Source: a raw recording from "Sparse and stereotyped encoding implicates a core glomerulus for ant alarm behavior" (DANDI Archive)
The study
The authors image odour-evoked calcium responses in the antennal lobe, the brain's first smell centre, of living clonal raider ants (Ooceraea biroi). They ask how alarm pheromones are represented across its glomeruli and how alike this is between individuals.

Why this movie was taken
It is one of many recordings, each of one odour (alarm pheromone, general odorant or paraffin oil control), and belongs to the general odorant experiment. A 60-day-old adult worker expresses GCaMP6s in olfactory sensory neurons (ObirOrco-QF2, 15xQUAS-GCaMP6s; the line also carries ie1-DsRed). Axons of these neurons end in the glomeruli, which brighten as calcium rises. 48% 3-hexanone is given from 2.3 to 7.3 s. Two-photon imaging of the right antennal lobe; up is lateral, right is anterior, though the picture may be rotated or mirrored. Left: fluorescence, dim planes brightened. Right: largest rise among planes over the first two volumes, black 0% or less to white +572%; falls are not shown, and movement or depth drift can cause speckle, patches or bright edges. Maximum projection of 8 of 33 planes (35-140 µm deep), so depth is lost. Sideways movement was corrected; bleaching was not. 40 frames, about 1.2 s apart, 0 to 47.18 s; 0.385 µm per pixel.

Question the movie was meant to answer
Does fluorescence in the antennal lobe change around the 3-hexanone stimulus, and if so where, when and for how long?

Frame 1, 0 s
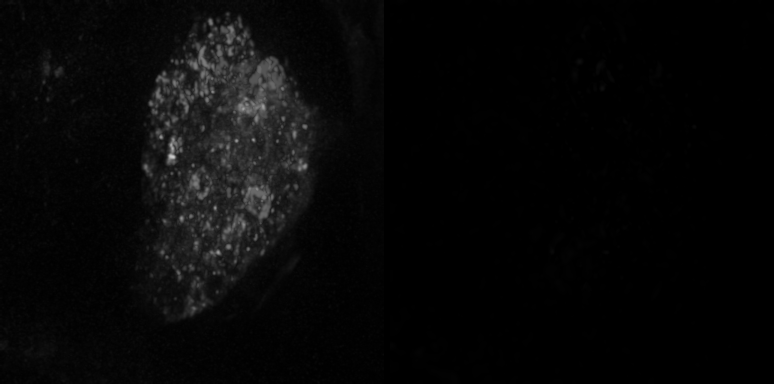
The antennal lobe is at rest before the odour arrives, its outline drawn by GCaMP6s inside the axon endings of olfactory sensory neurons. These neurons have their cell bodies in the antenna. In insects generally, each expresses mainly one odorant receptor paired with Orco, forming an odour-gated cation channel, and axons sharing a receptor converge on the same glomerulus. Clonal raider ants have roughly 500 glomeruli, an expanded array linked to their chemical communication. There the axons pass signals to projection neurons and local interneurons, which are not labelled, so the movie reports sensory input and not the lobe's output.

3-Hexanone, a ketone used here as a general odorant, will test which glomeruli receive input: spikes reaching the terminals should open calcium channels and brighten GCaMP6s there.

Resting fluorescence fills the lobe unevenly, with dense grains toward its lateral end and several larger compact patches that are probably individual glomeruli. The grains may be axon swellings or clumped indicator; brightness here reflects indicator amount and packing as well as resting calcium, so bright does not mean active. The change map is almost black, as expected because this volume helps define the baseline, so it cannot by itself prove the neurons silent.

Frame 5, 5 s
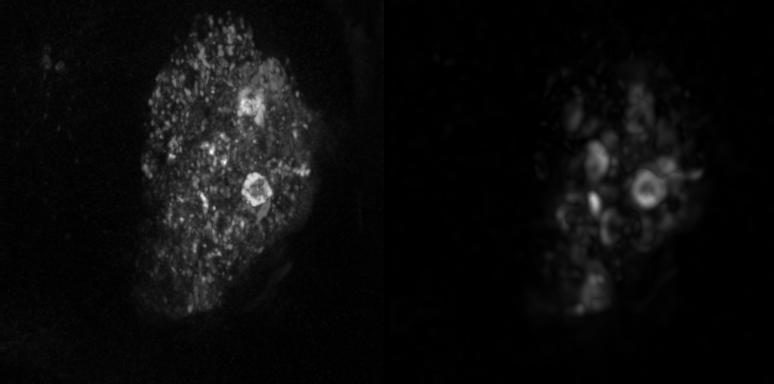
3-Hexanone has begun to drive sensory neurons, and calcium is rising in their axon endings in particular glomeruli. The response builds over about two volumes: almost nothing beyond speckle at odour onset, then by 4 s one clear glomerulus in the anterior half has about doubled its fluorescence and the lateral compact patch has begun to brighten too. By 5 s several more targets join in the middle of the lobe and near its medial end, and a small elongated one already rises more steeply than the first responder. The stagger may reflect differing receptor sensitivity while odour concentration climbs, although planes within one volume are also scanned at slightly different moments.

The first responder was a compact patch at rest, supporting its identity as a glomerulus. GCaMP6s now lights its rim, leaving a dimmer core; in honeybees, sensory axons end mainly in the outer region of each glomerulus (PMC4148592). A thin strand toward the anterior edge also brightens, perhaps incoming axons.

The grainy lateral end shows little rise, so the input is selective. Grains rearranged from 2 s, and a bright posterior cluster dimmed by 5 s, suggesting depth drift; the fainter crescents may therefore be partly movement.

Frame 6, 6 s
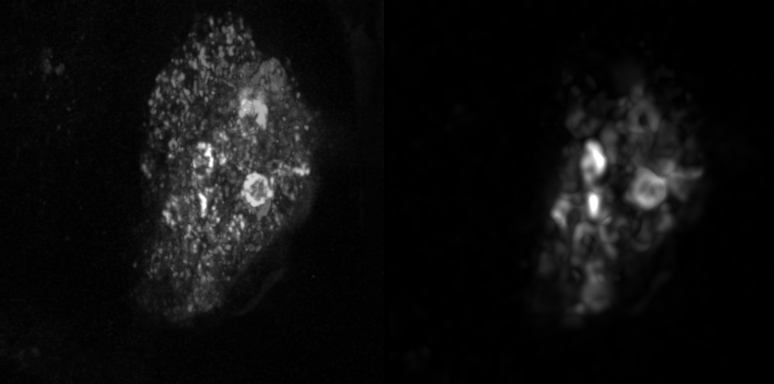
With the odour still on, sensory input keeps growing and shifts in weight toward the middle of the lobe: calcium climbs fastest in two neighbouring targets, both now above the first responder. The larger has become a bright, broken rim around a darker core in the fluorescence, the same shell pattern as the first glomerulus, so it is probably a glomerulus too. The small, elongated one just medial to it may be a small glomerulus or a glomerulus cut at its edge. Both reach the top of the change scale in places, which hides their true peaks. A patch at the posterior edge has tripled its rise since 5 s, and the medial end gains a little.

The first responder has slowed but is still rising, from about +215% to +275%. Its early start and slower climb would fit sensitive receptor neurons nearing the limit of their firing or of the indicator; presynaptic inhibition of sensory terminals, known in flies (PMC4994068), could contribute but is not visible here. The glomeruli therefore differ in time course as well as strength.

The lateral compact patch stays well above its resting brightness, and a ring of increase appears just medial to it. Its changing shape suggests two structures at different depths, with depth movement deciding which one shows.

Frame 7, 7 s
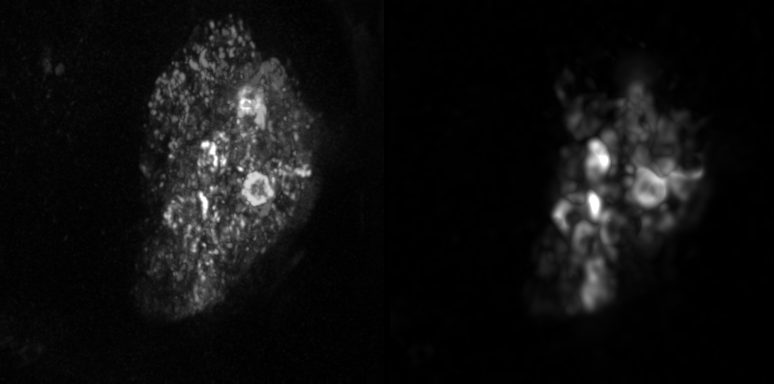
Sensory input is still growing as the odour pulse ends. The first responder climbs to about +310%, the two mid-lobe targets rise a little further while still reaching the top of the change scale in places, and more than a quarter of the lobe area has now more than doubled its fluorescence. No glomerulus shows a clear decline under continuous 3-hexanone, so adaptation of the receptor neurons is at most partial over these seconds; GCaMP6s's slow kinetics would also smooth out a modest fall in firing.

Weaker inputs gain most in proportion. The medial end rises by more than half since 6 s, the anterior strand by about a third and the posterior-edge patch slightly. These may be less sensitive neurons recruited late as odour builds up at the antenna.

The lateral compact patch also brightens again, to about twice its resting fluorescence, so odour-driven calcium there is likely, even though its shape keeps changing. The larger mid-lobe glomerulus now shows clumps in place of its broken rim. Continuing depth drift probably explains both changes of shape.

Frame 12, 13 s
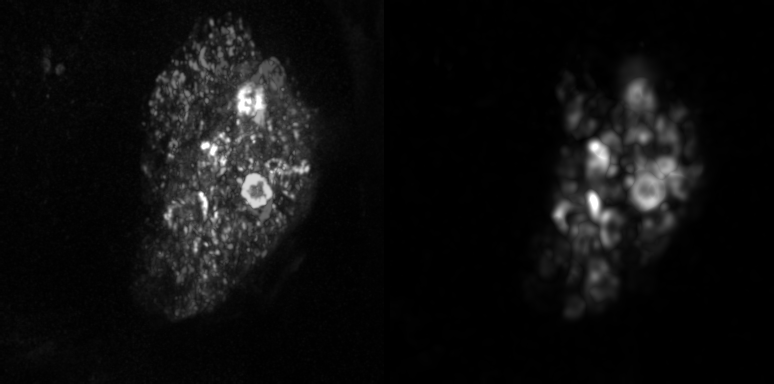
Sensory input outlasts the odour: it peaks about 1-2 s after 3-hexanone stopped, when roughly a third of the lobe area has more than doubled its fluorescence, and almost 6 s afterwards calcium remains high in the strongest glomeruli. The small elongated target still reaches the top of the change scale, and the first responder holds a strong, more complete ring at about +310-330%. GCaMP6s releases calcium at roughly 1-5 per second at room temperature (PMC5138832), too fast to explain so little decline, so receptor neurons may still be firing, perhaps because this concentrated odour lingers near the antenna or leaves their receptors slowly. Slow calcium clearance from the terminals could add to this.

Decay is uneven. The medial-end input falls first, losing more than half its rise between 8 and 13 s. The posterior-edge patch has lost about a quarter since 10 s, the larger mid-lobe glomerulus about a seventh. Weaker-driven neurons may drop below firing threshold sooner, though depth movement can also change these smaller signals.

The lateral compact patch has brightened to about three times its resting value, a strong response that began during the odour. Its shape and size alternate between volumes, so depth movement modulates how much of it is seen.

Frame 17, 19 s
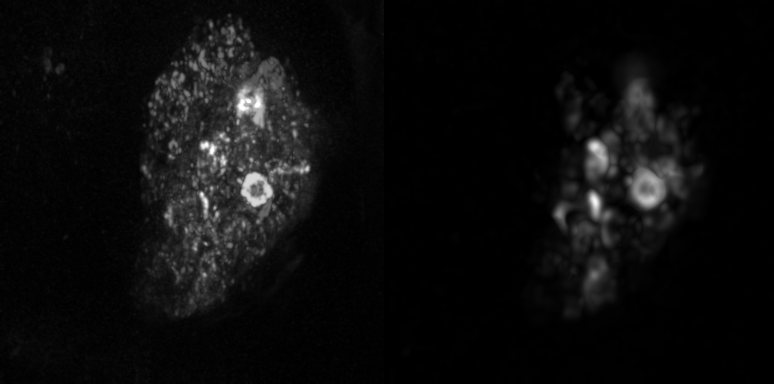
Sensory input is now withdrawing unevenly. Twelve seconds after 3-hexanone stopped, the first responder's terminals still hold a full, strong ring, only about 4% below its level at 13 s, while calcium is falling in many other targets. Both mid-lobe targets lose a fifth to a quarter of their rise, the elongated one narrowing and dropping from the top of the change scale. The posterior-edge patch loses more than a third, neighbouring crescents fade further, and the weak rise around the first responder has thinned.

The glomerulus that responded first is thus among the slowest to decay. Its receptor neurons may be sensitive enough to detect residual odour, though GCaMP6s near saturation could hide an early calcium fall. Bleaching may exaggerate the declines elsewhere but cannot explain the persistence.

The lateral compact patch also holds on, at more than twice its resting fluorescence, switching between stronger and weaker volumes without a clear fall.

The anterior strand and several crescents changed shape briefly at 16-17 s, then largely reverted, which fits tissue movement better than a new response.

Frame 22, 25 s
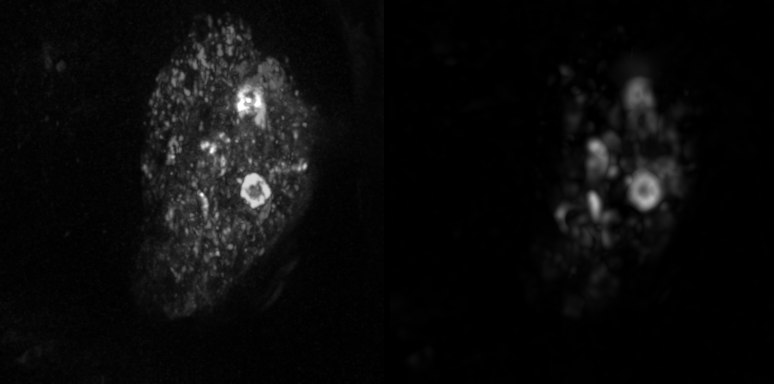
Sensory input is contracting onto two slow sites, the first responder and the lateral compact patch. Eighteen seconds after 3-hexanone ended, the first responder's terminals still form a strong ring, about a tenth dimmer than at 19 s, while calcium falls by about a third in the larger mid-lobe glomerulus and by over a fifth in the small elongated one. The first responder, overtaken during the odour, now matches the elongated target and exceeds the larger one. This divergence fits receptor neurons that differ in how long they keep firing, or terminals that differ in calcium clearance; indicator saturation in the ring could still hide some decline.

The lateral compact patch keeps a large rise, at more than twice its resting fluorescence, while its shape settles. That makes sustained input there likely, although how much is seen still depends on depth.

The medial-end signal dips, partly recovers at 23 s, then nearly vanishes. This stop-start course suggests movement in depth on top of any true decay.

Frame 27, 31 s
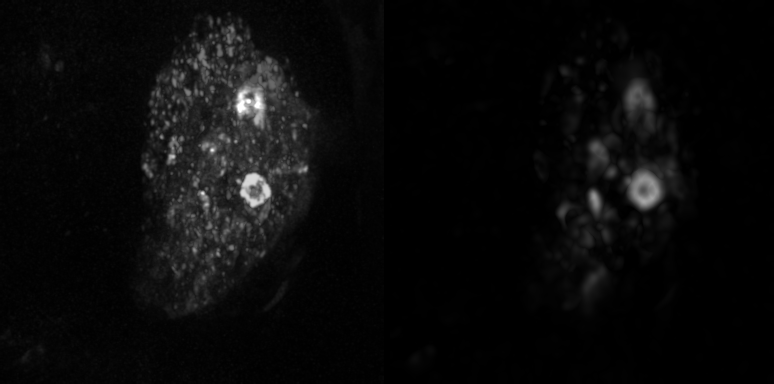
Sensory input keeps draining from the mid-lobe targets while the first responder holds on. Twenty-four seconds after the odour ended, its terminals still form a strong ring, little dimmer than at 25 s. The larger mid-lobe glomerulus has lost over two fifths of its rise since then, and the small elongated one about a third. Such different decay among neighbours argues against slow GCaMP6s kinetics alone; prolonged firing or slower calcium clearance in the first responder's neurons remains likely.

The lobe also seems to shift between two depths. At 27 and 30 s both mid-lobe targets brighten, the lateral patch weakens and the medial-end signal disappears; at 28, 29 and 31 s this reverses. Brain pulsation or the ant's movements could cause this, and calcium entry need not have changed. The mid-lobe decline persists when similar-looking volumes are compared, so it is probably real.

Even in its weaker volumes the lateral patch stays about 75% brighter than at rest, so its sustained calcium does not depend on one favourable depth; only its size does.

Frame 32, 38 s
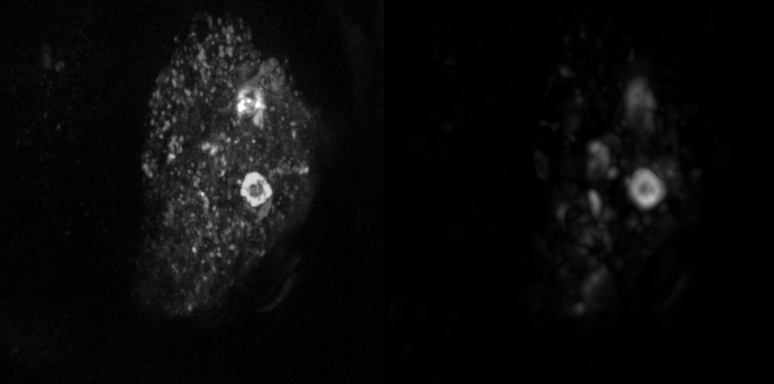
Sensory input has settled into a slow tail, with the first responder still dominant. Thirty seconds after 3-hexanone ended, its terminals keep a strong ring, slightly thicker at 38 s than at 31 s. Persistent calcium best explains the lack of decline, and since bleaching would dim the ring, it cannot be sustaining it. The slight thickening is more likely a different optical slice through the shell than renewed firing.

The small elongated target continues to fade slowly, while the larger mid-lobe glomerulus barely changes. Their remaining calcium probably clears slowly, or a few neurons still fire, but a lasting depth offset from baseline could add to what remains.

The lateral patch stays at about twice its resting fluorescence, dipping at 34 s as the elongated target briefly brightens. The medial-end signal is absent at 33 and 35 s, faint at 36 s and back at 38 s, so it no longer follows the two-depth alternation I described at 31 s; the movement is probably more complex. Its flicker is not evidence of new odour input.

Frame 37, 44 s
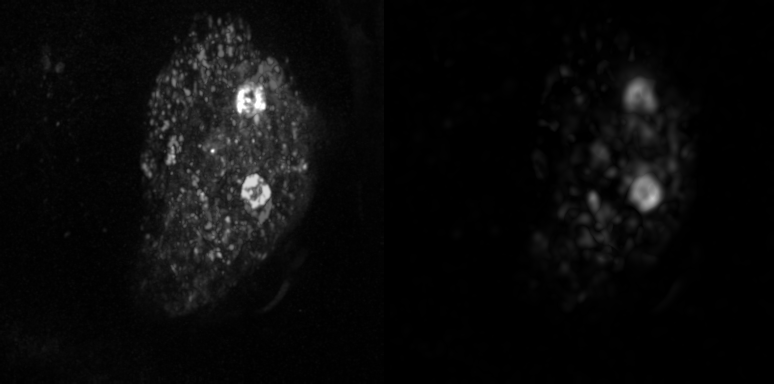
The sensory tail continues, but the slice of lobe being sampled is probably changing faster than calcium is. At 39-40 s the unresponsive lateral grains look most like their resting pattern, and there the first responder's rise is still about +250-260% and the lateral patch about +90-120%, so neither can be a depth offset alone. About 36 s after 3-hexanone ended, the first responder still carries a strong rise, only slightly dimmer than at 38 s. Its shell looks more broken and its dark core is less distinct in the change map.

The larger mid-lobe glomerulus loses about a third of its remaining rise between 39 and 44 s, and the small elongated target fades by a similar share. Over the same seconds the lateral patch brightens steadily into a ragged rim, regaining the size it had at 13-23 s. New odour input this late is unlikely, and grains around the mid-lobe rearrange too, so this opposite change resembles the see-saw between depths I described at 31 s.

The medial-end signal returns at 42 s and is gone by 44 s, again more like movement than firing.

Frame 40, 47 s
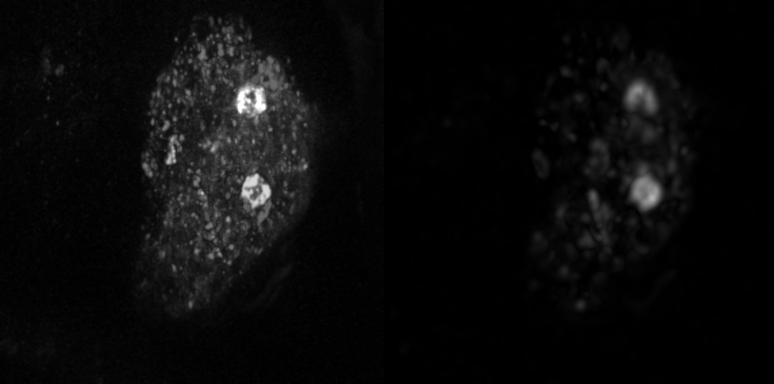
The recording ends before the sensory input has fully cleared. Forty seconds after 3-hexanone stopped, the first responder's terminals keep a strong ring at about +235%, only slightly dimmer than at 44 s, and the lateral patch holds about +200% without growing further. Prolonged receptor-neuron firing, lingering odour or slow calcium clearance could each sustain them, and this movie cannot separate them.

The mid-lobe targets have fallen to less than a fifth of their peak but are not back at baseline. The small elongated one fades further, to about +95%, while the larger glomerulus stays near +60% and shows a faint ring at 47 s as its grains rearrange, which fits a new depth slice better than renewed firing. A medial-end spot flickers back in that same volume, supporting the same reading. Because the lateral patch has stopped brightening, its rise up to 44 s was not the start of a growing response.

Overall, 3-hexanone reached its first glomerulus and the lateral patch within about 2 s and recruited some twenty sites by the peak; their sensory terminals then decayed at very different rates.

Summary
Olfactory sensory neurons carry odour signals from the antenna into the antennal lobe, where GCaMP6s reports calcium in their axon terminals. In insects generally, neurons sharing a receptor converge on one glomerulus, so an odour becomes a pattern of active glomeruli.

At rest (0 s) the lobe showed uneven fluorescence and almost no rise. 3-Hexanone drove one anterior-half glomerulus and, more weakly, the lateral compact patch by 4 s, then two mid-lobe targets and many weaker posterior and medial sites from 5 s. The mid-lobe targets became strongest by 6 s. Input kept growing through odour end and peaked at about 8-10 s, when some twenty sites and roughly a third of the lobe area had more than doubled. Calcium then fell at different rates. The first responder kept a strong ring and the lateral patch stayed at over twice its resting fluorescence at 47 s, while the mid-lobe targets fell to less than a fifth of their peak. The grainy lateral end stayed mostly quiet. Depth movement reshaped many weaker signals, and the unlabelled projection neurons leave the lobe's output unknown.

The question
Yes: fluorescence rises around the stimulus, broadly but selectively. The 0 s map is nearly black, the 4-5 s frames show onset within about 2 s of odour delivery, and 8-10 s shows the full pattern. At 19 s most strong sites remain raised; by 47 s the first responder and lateral patch are still strong, so their responses last beyond the recording. An ethanol trial in the same ant gave only movement-like speckle and weak patches (at most about 4% of the lobe above +50%, none doubling), and a second 3-hexanone trial repeated the main pattern, so airflow or movement alone does not explain it. A comparable study also found broad responses to 48% 3-hexanone, most often in young ants (PMC11265976). The medial end and crescents remain partly confounded by depth drift, and no paraffin oil trial was compared.

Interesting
1. The first responder and lateral patch outlast their neighbours by tens of seconds. Their neurons may keep firing, or their terminals may clear calcium slowly; in fly larvae some odorants make a receptor fire for minutes after a brief pulse (PMC4735300). The persistence is likely real: at 39-40 s the resting grain pattern largely returns while both stay raised. In the second 3-hexanone trial both also persisted, though they faded more. In the ethanol trial both start bright and dim by about a third while the grains change by only about a tenth, as leftover calcium from an earlier odour would, though trial order is not known. Antennal recordings, lower doses and measured odour clearance would separate the causes.

2. The brightest terminals form a shell around a dimmer core. Sensory axons may end mainly in the glomerular rim, as in honeybees (PMC4148592) and hornets (PMC5469875), leaving the core to other neurons. I am fairly confident of the shell, less of its cause; the core's proportional rise is nearly as large, perhaps from out-of-focus rim light or some axons within it. Co-labelling sensory axons, projection neurons and synapses would test this.

3. The lateral patch probably contains more than one structure: a clumped ring and a neighbouring one just medial to it take turns as depth shifts. It is an early, lasting responder whose apparent size depends on the slice. Volumetric registration against a calcium-independent marker would test it.

